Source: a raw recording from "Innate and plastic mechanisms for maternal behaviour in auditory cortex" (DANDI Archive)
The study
Isolated mouse pups emit ultrasonic distress calls, and virgin females can learn to retrieve them while co-housed with a mother and litter. The authors imaged excitatory or inhibitory neurons in auditory cortex of female mice during tones, recorded pup calls and calls morphed to be faster or slower, to ask how much call sensitivity is innate and how experience and oxytocin shape it.

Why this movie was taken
It is one of many recordings, made across mice and stages of co-housing so that responses can be compared. Here mouse NV115 (C57BL/6), a pup-naive virgin female, is imaged in vivo at baseline, before co-housing. Pup calls with changed intervals between syllables were played; sound times are not stored. The session name includes '61f', listed as a prototypical call; its other numbers are unexplained. One grey panel shows a calcium indicator (type not recorded) in excitatory neurons; brighter means more calcium, which rises with firing. The excerpt is raw frames 466-699 of 820, 3.9 frames/s, 59.14 s, with a 3-frame (0.8 s) running mean, slight smoothing, fixed contrast and gamma 0.7. Motion and bleaching are uncorrected; scale and orientation are unknown.

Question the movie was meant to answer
Does fluorescence of individual excitatory neurons change while morphed calls are played to a naive female, and if so, in which cells and when?

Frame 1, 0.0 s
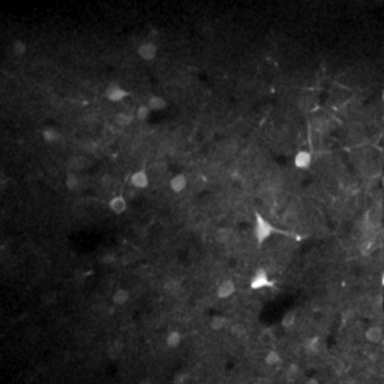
This is a living patch of auditory cortex in a pup-naive female, where excitatory neurons carry a calcium indicator. These cells gather sound-driven input from thalamus and neighbouring cortex through their dendrites, while local inhibitory neurons, unlabelled here, restrain them. When an excitatory cell spikes, voltage-gated channels admit calcium and the indicator brightens within a fraction of a second, then fades over about a second or more as calcium is pumped out. The experiment asks which neurons respond to pup calls with altered syllable timing before the female has any maternal experience.

In this frame a sparse set of cell bodies stands out from a haze of fine dendrites and axons, and the unlabelled dark gaps are probably blood vessels. One neuron is a ring, its nucleus darker than its cytoplasm, either because the nucleus holds little indicator or because calcium is low there; several others look evenly filled, which can reflect indicator in the nucleus or the plane missing it. A triangular neuron extends a dendrite-like process to a bright spot, perhaps where it turns through the plane. A very bright, irregular cell lies beside a large vessel. One frame cannot separate firing from indicator level, so these brightnesses serve as each cell's starting point. Most cells are dim, consistent with sparse firing: in awake rat auditory cortex, sounds drive high rates in under 5% of neurons at any instant (PMC2214813).

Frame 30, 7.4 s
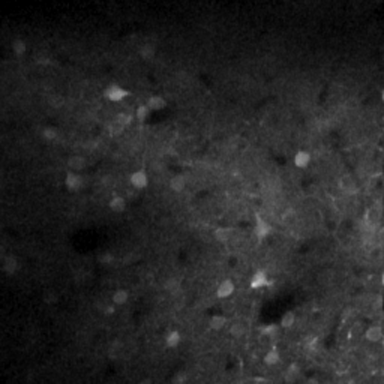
The triangular neuron is clearing calcium from activity that began before this excerpt. Its soma, process and bright spot fade together, mostly within the first 3-4 s, while nearby vessels stay in place, so focus drift is an unlikely main cause. This shared decline suggests spikes had loaded the whole cell, probably a burst or tapering train, since the fade outlasts a typical single-spike signal. Its initial brightness was therefore largely activity, not just heavy expression. The cell beside the large vessel dims only partly, and two other neurons also fade.

The population is not simply quieting. The compact bright neuron dips to about 2 s, brightens again by 3.6 s, then declines, consistent with renewed firing. A pale ring-shaped neuron beside the triangular one brightens briefly near 1 s, and a dim neuron on the far side of the field flickers on with a thin process at 3.3 s and fades slowly. The clearest new event is in a pointed neuron near a small vessel: its soma and radiating dendrites brighten between 4.1 and 5.1 s, as spikes loading the whole cell would do. A neuron across the large vessel follows more weakly at 5.4-6.7 s, and fine processes elsewhere light up near 6 s, probably dendrites or axons of active cells. This staggered, cell-specific activity could be call-driven or spontaneous; without sound times, the frames cannot say which.

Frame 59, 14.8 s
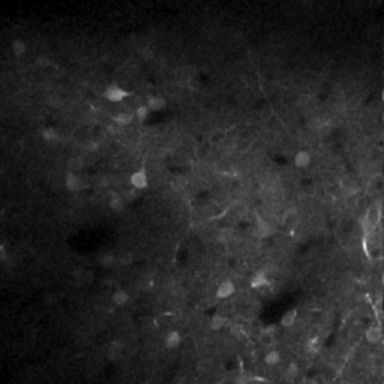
Individual excitatory neurons are firing in turn against a mostly quiet population. The compact bright neuron is dim at 8.7 s, brightens strongly by 10.0 s, then fades over about 4-5 s to below its starting level. This quick rise and slow decay fits a burst followed by calcium clearance, and confirms that the cell is repeatedly active. By 14.8 s, the neuron with the thin upright process brightens in both its soma, now ring-like, and the nearest part of that process, as expected when spikes load cytoplasm and dendrite together. The triangular neuron continues to dim.

Neurites are active too. Many fine ones light up near 8.7 s and mostly subside by 11.3 s, perhaps from shared input. A thick, branching process at the field's edge flares by 13.6 s, with a beaded one nearby. The thick one is probably a dendrite, carrying either a local calcium event or spikes from an out-of-plane soma. The staggered timing shows no single population-wide response, but calls could still drive some cells.

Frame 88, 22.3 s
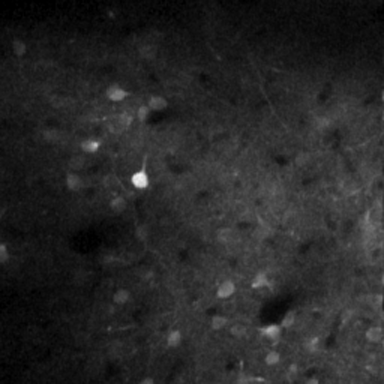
The neuron with the thin upright process is firing strongly, probably in a sustained burst. Its soma goes from a bright ring at 16.1 s to evenly filled by 17.4 s, stays near maximum to about 19.7 s, then begins to fade. The filling may be nuclear calcium, but display saturation or a slight focus shift could also hide the dark nucleus. Its upright process, probably the apical dendrite, and apparent branches beyond it light up at 16.1-17.4 s. The branches dim while the soma stays bright; thin dendrites clear calcium faster because they have more membrane per volume, though brief focus shifts could also hide them.

Other neurons follow separately. One across the large vessel brightens with its processes by 17.4-18.4 s, the ring neuron below the upright-process cell flickers on near 18.5-19 s, and a neuron between the upright-process cell and the pointed cell rises sharply at 20.0-20.7 s. All three are already fading. The compact neuron continues to lose calcium and fades almost into background, and the thick edge dendrite also dims. The activity remains cell-specific and staggered, so no shared call response is evident.

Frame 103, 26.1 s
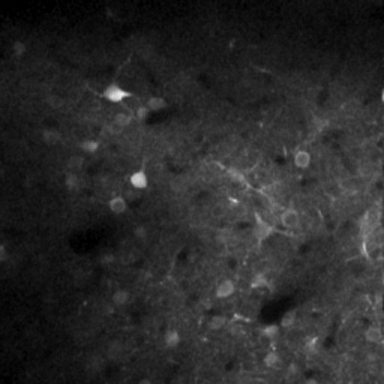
Several excitatory neurons have now become active almost together, the closest yet to a shared response. First, from about 24.3 s, the pointed neuron near the small vessel brightens along with its radiating dendrites, as expected when spikes load the whole cell, while a curved process at the field's edge flares. Then, between 25.6 and 26.1 s, three ring-shaped neurons, the triangular neuron and a long branching dendrite emerge from the haze. Two of the rings are known cells: the compact neuron and the ring neuron below the upright-process cell. The compact neuron was evenly filled while quiet, so its nucleus probably contains indicator, and its new ring suggests calcium rising first in the cytoplasm. Vessels and other somata hold their place, so a large focus shift is unlikely. Common input probably recruited this group, either from a call or a spontaneous network event; the smoothing blurs the exact order.

Meanwhile, a small neuron below the upright-process cell flickers on with its neurites at 23.0 s and fades. The upright-process neuron dims slowly yet remains evenly filled, so saturation alone no longer explains its hidden nucleus.

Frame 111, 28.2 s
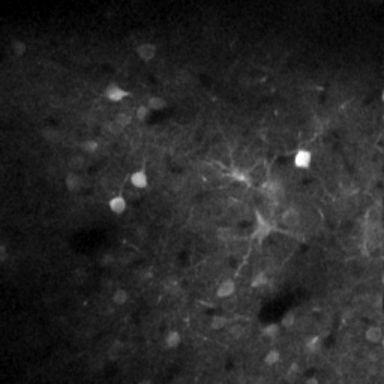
The group recruited near 26 s is now diverging: some neurons fire harder while others recover. The compact neuron, beside the small round vessel, goes from ring to fully bright between 26.4 and 27.6 s and stays there, suggesting a strong burst or sustained firing. Its nucleus starts at little more than half the brightness of its rim and catches up within about a second, before most of the soma saturates, as expected if calcium reaches the nucleus after the cytoplasm. The ring neuron below the upright-process cell also fills by 27.4 s and reveals its own thin process. It fills without saturating while the third ring neuron, beside the triangular cell, stays hollow and fades, so a whole-field focus shift is unlikely.

The triangular neuron's soma and long dendrite peak by about 27 s, then begin to fade. A beaded process below it keeps brightening to about 27.7 s, after the soma has turned down, so it may be a passing neurite and not the cell's own dendrite. The branching dendrite proves to radiate from a bright hub, perhaps a soma edge or a branch point, and also peaks near 27.1-27.4 s. Meanwhile the pointed neuron loses calcium, its thin dendrites first. The near-common onset supports shared input, with each cell's response set by its own synapses and inhibition; whether a call triggered it remains unknown.

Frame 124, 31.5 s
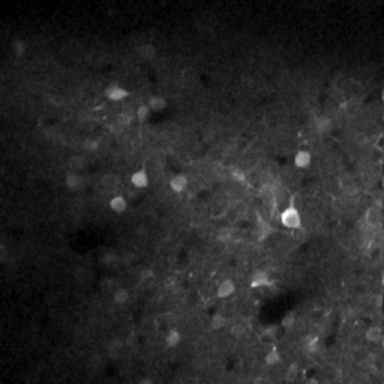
The earlier group is clearing its calcium while a second, smaller set of excitatory neurons fires. The beaded process below the triangular neuron disappears into background by 29.2 s while that soma fades more slowly, and the compact neuron falls from its plateau, suggesting its strong firing has ended or slowed. The pointed neuron instead brightens a little again near 29 s with a dendrite.

Between 29.2 and 30.5 s, two separate neurons rise together. The one beside the triangular cell goes from a faint ring to intense, with a thick process, probably its apical dendrite, lighting up too; it stays bright, probably through continued firing. The other peaks near 30.5 s and is already fading. Its nucleus is about 70% as bright as its rim at 30.0 s and equal by 30.7 s, far below display maximum, as expected if calcium reaches the nucleus late. Vessels and neighbouring somata hold position, arguing against a large focus shift.

By 31.5 s the cell beside the large vessel brightens mainly at one edge and its processes, perhaps starting in a dendrite. Different neurons thus join successive groups about 4 s apart; either successive calls or spontaneous network events could recruit them.

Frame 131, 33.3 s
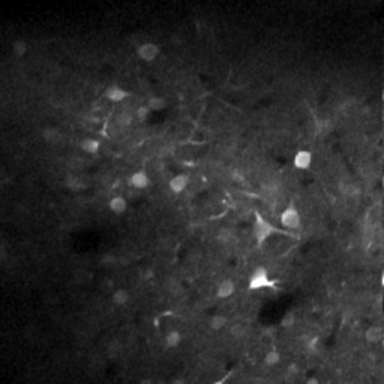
A third bout of activity is under way, and it mostly recruits neurons that have fired before. The cell beside the large vessel climbs steeply to near-maximum by about 33.3 s, its short processes lit, which suggests sustained firing. Its first-lit edge remains brightest as the rest of the soma fills, so that edge may simply be cytoplasm in the plane, weakening my dendritic-start suggestion.

Between 32.8 and 33.3 s, the triangular neuron lights up again with its long dendrite, while the beaded process below it stays dark, so that process probably belongs to another cell. The compact neuron brightens again in the same half second, and a hollow ring brightens near the dim margin. The triangular cell's intense neighbour from the previous group fades, losing its upright dendrite first.

Scattered neurites brighten from about 32 s, before most of these somata, perhaps from shared synaptic input or spikes in out-of-plane cells; a slight focus shift could contribute. Bouts now recur every 3-4 s with changing membership, compatible with repeated calls or spontaneous network events.

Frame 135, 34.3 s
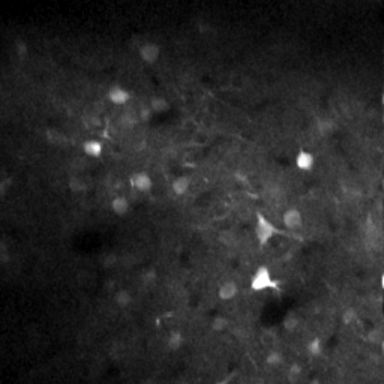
The third bout is moving on: other previously active neurons are joining while earlier members recover. Far from the large vessel, the neuron between the pointed and upright-process cells, which last fired near 20 s, is firing hard beside a short branching neurite, brightening first at one side by 33.5 s and across most of its soma by 34.3 s. The pointed neuron near it also brightens again, though it rounds up as its tips disappear. The cell beside the large vessel stays near maximum and fills more evenly, and the compact neuron also stays bright, so both are probably still spiking.

The triangular neuron's soma holds while its long dendrite dims after 34.1 s, and its formerly intense neighbour keeps losing calcium. The scattered neurites that preceded this bout fade mostly after 33.8 s, as fast clearance in thin processes would produce. However, the tissue shifts slightly just then, so a small focus change may exaggerate that loss and the pointed cell's new shape. It cannot easily explain the strong, cell-specific rise near the branching neurite.

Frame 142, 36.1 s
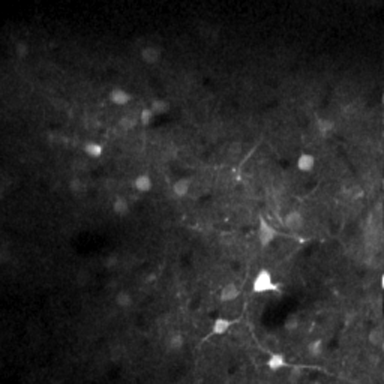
A fourth set of excitatory neurons is firing, about 2-3 s after the third bout. A small neuron near the vessel on the pointed cell's side leads: its soma and thin process brighten by 35.3 s and are already fading at 36.1 s. On the near side of the large vessel, two previously dim neurons rise from 35.3-35.6 s, and their long dendrites become visible by 36.1 s, consistent with spikes loading soma and dendrites together. Their converging processes are probably neighbouring dendrites and do not show that the cells are connected.

The triangular neuron dims while the spot at the end of its long dendrite brightens, perhaps local calcium entry or a crossing axon. A thick neurite with bright puncta also appears near the field's centre. The tissue shifts slightly by 35.3 s, so focus may help reveal these thin structures. The compact neuron and the one beside the now-lost branching neurite are clearing calcium, while the cell beside the large vessel stays near maximum, probably still spiking.

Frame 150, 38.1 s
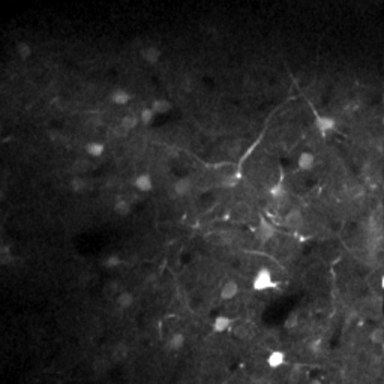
The fourth bout is spreading into dendrites and at least one more excitatory neuron. A pyramidal-looking cell near the dim margin brightens from about 36.4 s, and by 37.4 s its straight process, probably the apical dendrite, is lit too, as expected when spikes load soma and dendrite. The punctate neurite near the field's centre proves to be a forked dendrite whose two long arms brighten over about 2 s. That is far too slow for a travelling spike, so it probably reflects building calcium, with the parent soma out of plane. Its crossing with the pyramidal cell's process need not be a contact.

The burst of neurites at 37.9 s is harder to read. Just then the two near-side neurons lose their dendrites, although the farther soma stays near display maximum, and the triangular neuron blurs. A focus shift therefore probably contributes, including to the small bright hub with its own process, which had begun brightening by 37.4 s. The cell beside the large vessel stays near maximum.

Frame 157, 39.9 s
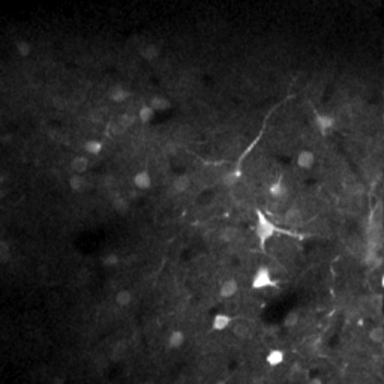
The triangular neuron, which was clearing calcium when the movie began, is firing hard again. Its soma and three processes brighten together from about 38.7 s, steeply between 38.9 and 39.4 s, and stay bright to 39.9 s. A nearly simultaneous rise throughout the cell fits a burst whose spikes load soma and proximal dendrites with calcium. The cell also sharpens as the earlier focus shift reverses, which exaggerates the rise. However, the steady vessels and a neighbouring round neuron that barely changes argue against focus alone. The bright spot on its long dendrite was visible beforehand and does not rise with the soma, so it may partly be a crossing neurite or an effect of depth.

Meanwhile the pyramidal-looking cell near the dim margin recovers, its apical process fading before its soma, and the forked dendrite dims more slowly. Many of the neurites that appeared near 37.9 s vanish by 39.4 s, supporting a focus contribution. The cell beside the large vessel stays near maximum.

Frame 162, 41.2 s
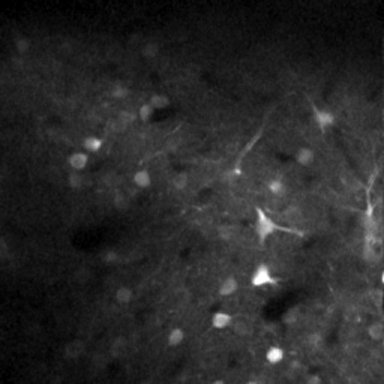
The triangular neuron still holds high calcium after its burst while other cells rise. Its soma and long dendrite dim after about 40.5 s, by roughly a fifth, but the tissue shifts and blurs at 40.7-41.0 s, when a quiet neighbouring neuron also loses about a tenth of its signal and the dendrite partly sharpens again by 41.2 s. Movement therefore explains much of this dip, and real clearance cannot be separated from it yet. The same shift probably helps erase one arm of the forked dendrite and the compact hub's process.

Three rises run against that general dimming. The neuron beside the lost branching neurite fires again, its soma brightening sharply between 39.9 and 40.5 s. A ring-shaped neuron next to it brightens steadily over the same second and beyond, its nucleus at first still comparatively dark. These rises suggest each cell's own spiking, with calcium in the second mainly in cytoplasm. At the field's edge, a thick branching dendrite and its junction also brighten from 40.2 s, perhaps from spikes in an out-of-plane soma, though focus could contribute. The cell beside the large vessel remains near maximum, so it is probably still firing.

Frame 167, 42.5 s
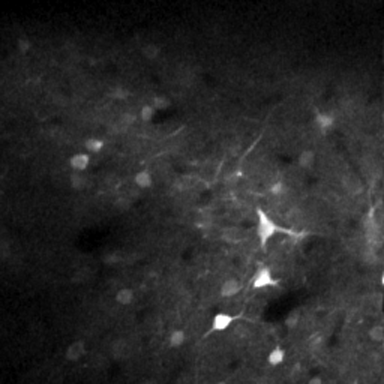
A neuron on the near side of the large vessel, one of the fourth-bout pair, is firing hard. Its soma rises from a moderately bright ring at 41.5 s to evenly filled by about 42.0 s and stays there. Two opposite dendrites light up with it: one is visible from 41.5-41.7 s, and by 42.5 s it forks, with one branch running toward the cell beside the large vessel. This rise over about a second fits a burst loading soma and dendrites; saturation may hide the nucleus. That branch's approach does not show a synapse.

The triangular neuron brightens again by 42.5 s, and its long dendrite shows a forked end. Its soma now exceeds its 39.7 s peak by about a fifth although a quiet neighbour is no brighter, so renewed spiking is likelier than restored focus. Fine neurites also appear at the field's centre, while the thick edge dendrite fades from 42.0 s. The tissue shifts slightly, so focus may exaggerate these thin-process changes. The ring neuron that began brightening near 40 s keeps rising and fills in, supporting its own spiking.

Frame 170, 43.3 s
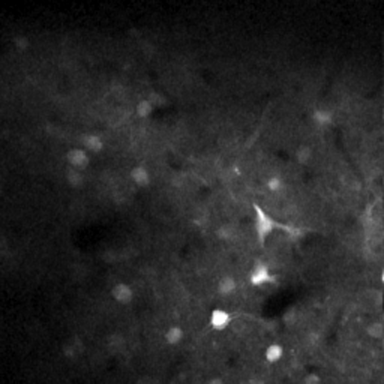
No new neuron clearly begins firing in this interval, and most of the apparent loss of activity probably comes from movement of the brain. From 43.0 s the somata shift together, fine neurites across the field fade at once, and quiet ring-shaped cells become smoother discs, as expected when the plane leaves their nuclear centres. The doubled dendrites at 43.3 s fit averaging across this shift, not new branches.

Against that loss, the strongly firing neuron near the large vessel keeps its soma at maximum, so its calcium is still high, through continued spiking or slow clearance. Its forked branch, clearest at 42.8 s, runs past the cell beside the vessel toward the triangular neuron, so it was not simply heading for that cell.

The cell beside the vessel drops below its long plateau, brightest again at one edge. The triangular neuron and the recently filled ring neuron also dim. Slower firing is possible in all three, but focus loss could explain it, so a steadier view is needed.

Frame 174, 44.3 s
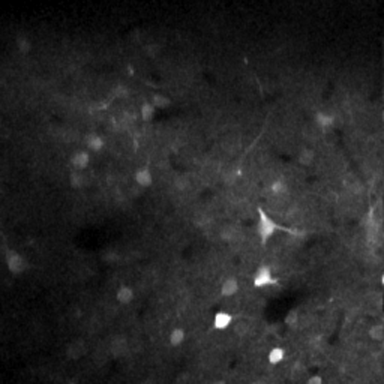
The strongly firing neuron near the large vessel is probably easing off, and its dendrites show this before its soma does. Its forked branch is still visible at 43.5 s, thins by 43.8 s and is nearly gone by 44.0 s, while the soma remains at display maximum. Thin dendrites clear calcium faster, and saturation could hide an early somatic decline. A focus change may contribute, but the triangular neuron's long dendrite sharpens again by 44.3 s while this branch does not return, which favours real clearance.

Elsewhere, a neuron at the field's edge, last seen faintly between about 2 and 6 s, reappears from 43.8 s and grows clearer, while short, branching neurites emerge near the small vessel. These could mark a new, modest bout of activity, but the tissue is still shifting and the plane may simply have reached them. The cell beside the large vessel stays below its earlier plateau even in this sharper view, making slower firing there somewhat more likely.

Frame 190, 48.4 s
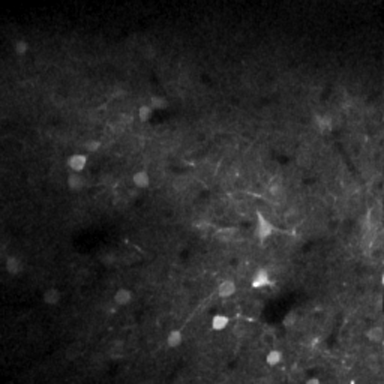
The strongly firing neuron near the large vessel is now clearing calcium: its soma falls gradually from display maximum after about 46 s, supporting the earlier view that its burst was easing. A beaded process running from it toward the vessel does the opposite, with two bright spots emerging at 47.1-47.6 s. These could be its own varicose axon or a neurite passing by, and a small depth change may help reveal them.

The triangular neuron also fades, yet a spot on its long dendrite, nearer the soma than the one that flared near 37 s, brightens from 45.1 s, peaks near 45.6-46.3 s and declines. Two spots lighting separately from each other and from the soma point to crossing neurites or local calcium more than to somatic spikes. The neuron at the field's edge, seen from 43.8 s, stays visible as the tissue steadies and fades only slowly, which favours real firing there.

Fine neurites light up in different patches: beyond the large vessel, near the small vessel, then around the triangular neuron. Such sequence suggests local activity, although slow drift could contribute. One somatic rise stands out: the former ring neuron in the cluster far from the large vessel, active near 42 s, brightens sharply between 47.6 and 48.4 s while its neighbours stay dim, probably a fresh burst.

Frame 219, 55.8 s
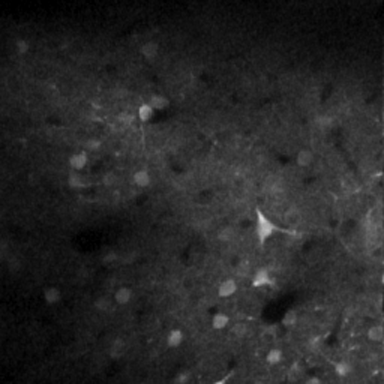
Activity passes to a neuron beyond the large vessel, then back to the triangular cell. The first neuron and its thick dendrite brighten by 49.7 s and peak near 50.9 s. The dendrite then fades ahead of the soma, which fits a burst followed by faster clearance from the thinner process. The dendrite reaches toward a patch of neurites already bright at 48.4 s, so that patch may have belonged partly to this cell. The compact neuron shows only a faint ring and a thin process near 50.5 s, perhaps a weak response or a slight depth change.

The triangular neuron rises sharply between 52.2 and 53.3 s, including its long dendrite, stays high at 54.5 s and then eases. Blur at 52.2 s exaggerates the step, but it now exceeds its clearer 48.4 s level, so renewed firing is likely. The cell beside the vessel and the near-side neuron keep dimming even in sharp views, supporting slower firing and clearance. The near-side neuron's beaded process fluctuates independently, so a passing neurite remains plausible.

By 55.8 s the small neuron at the vessel near the pointed cell, which led the bout at 35 s, brightens anew, probably firing again. The thin process below it lit with this cell at 35 s too, so it is probably its own dendrite.

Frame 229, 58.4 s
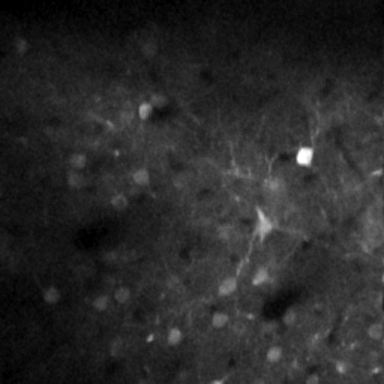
The compact neuron, almost invisible for the past ten seconds or more, begins one of the strongest bursts of the excerpt, having fired comparably near 27 s and 34 s. Its cytoplasm appears as a ring at 56.6-57.1 s, with the nucleus about half as bright, and the nucleus catches up by 58.4 s. The same order was seen near 26-27 s, and this cell is evenly filled when quiet, so calcium reaching the nucleus about a second after the cytoplasm fits better than focus or saturation alone. A branching dendrite lights up from 57.1 s and a thin process on the opposite side by 57.6 s; a small tissue shift probably helps hide the latter at the end.

Fine neurites between this cell and the triangular neuron also emerge by 57.6 s. So does the beaded process below the triangular soma, while that soma dims. This process also lit alongside the compact cell near 27 s yet stayed dark during the triangular cell's firing at 34, 39 and 42 s, so it is probably a passing neurite.

The small neuron at the vessel near the pointed cell and its nearby neurites peak around 56.3-57.1 s, then fade. Activity remains cell-specific to the end, but without sound times it cannot be assigned to calls.

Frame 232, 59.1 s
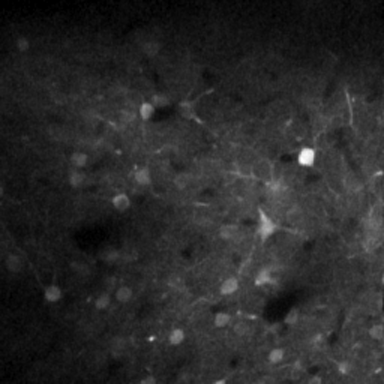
The compact neuron still holds a high calcium load as the excerpt ends, with its soma near display maximum. Its branching dendrite weakens, as faster clearance from a thin process would produce, but the brain is moving and this probably contributes. From 58.6 to 59.1 s the somata shift together, the triangular neuron's long dendrite fades while its soma broadens, and unrelated neurites sharpen at the field's far edge. A faint soma with two processes across the small vessel also appears, so its emergence cannot be read as firing alone.

The ring neuron below the upright-process cell, near the large dark vessel, brightens steadily from about 58.1 s while its neighbours change little, probably firing again as it did with the compact cell near 26 s. A faint neuron at the dark margin beyond that vessel brightens with a thin process over the same second. The record ends too soon to see either peak. The fine neurites above the triangular cell converge on a blurred hub, at the place where a small hub with its own process lit near 38 s, so I now think many belong to a neuron mostly out of plane.

Overall, individual excitatory neurons in this naive female do change calcium, but linking them to calls requires the missing sound times.

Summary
Excitatory neurons of auditory cortex integrate synaptic input through their dendrites, restrained by unlabelled inhibitory cells. When they spike, calcium enters soma and dendrites and brightens the indicator. Thin dendrites usually faded before somata, consistent with their faster calcium clearance, though brain movement exaggerated some of these losses.

Activity was sparse and staggered, and much of it came from the same cells firing repeatedly. The triangular cell faded over the first seconds and rose again near 26, 33, 39, 42 and 53 s. The compact neuron beside the small round vessel peaked near 3.6, 10, 28, 34 and 58 s, and the pointed neuron near 5, 25, 29 and 34 s. Others, such as the upright-process cell from 15 s, had one long event. Several cells rose close together at about 24-26 s, and an almost continuous run of onsets followed from 28 to 42 s, densest at 32-34 s. The cell beside the large vessel stayed near display maximum from about 33.5 to 42.5 s, and a near-side neuron fired near 36 s and harder at 42 s. Most bursts lost half their signal in about 2-4 s.

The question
Partly answered. Fluorescence of individual excitatory neurons clearly changes during this morphed-call recording in a naive female. The compact neuron is bright at 28.2 s, dim at 43.3 s and bright at 59.1 s. The large-vessel cell is dim at 28.2 s, saturated at 38.1 s and dim again by 59.1 s. A near-side neuron peaks around 43.3 s. These opposing changes cannot come from bleaching or a uniform focus shift, although tissue movement, largest at 43-44 s, makes some dendritic changes uncertain. The movie cannot show whether calls, particular syllable intervals or spontaneous activity caused these responses, because sound times are missing. It also cannot show innate call sensitivity or effects of experience.

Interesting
1. The triangular cell, the ring neuron beside it and the ring neuron below the upright-process cell rose together near 26 s. In another baseline recording of the same field, these three rose within about half a second of each other, while the compact neuron and other neighbours stayed flat. They may share input. As for regular waves, confidence is low: among 19 hand-followed somata, at most six began within any 1.5 s, which shifting each cell's onsets at random matched in about one trial in six, and a planted group had to reach seven to stand out reliably. Motion-corrected traces aligned to sound onsets, with silent trials, would test both ideas.

2. The large-vessel cell held high calcium for about 9 s while neighbours rose and fell, and the other baseline recording also shows it elevated for many seconds, with separate peaks. This could be sustained firing, slow clearance or closely spaced bursts hidden here because up to three quarters of its soma was at display maximum. The prolonged elevation is fairly certain, its cause is not. Unclipped traces and targeted electrical recording would distinguish these.

3. In the compact neuron the nucleus was as bright as the rim at rest, fell to little more than half of it as bursts began near 26 and 57 s, and caught up in about a second. A cell that never saturated did the same at 30 s. This fits indicator present in the nucleus and calcium reporting late there, where it could influence gene expression. Nuclear calcium signals are known to be slower, although these indicators are usually mostly excluded from the nucleus (PMC10060165); in cultured hippocampal neurons calcium crosses the nuclear envelope freely without a measurable delay (PMC1950097). Confidence is moderate, since the 0.8 s averaging limits the timing. Fast volumetric imaging with a nucleus-targeted indicator would test it.

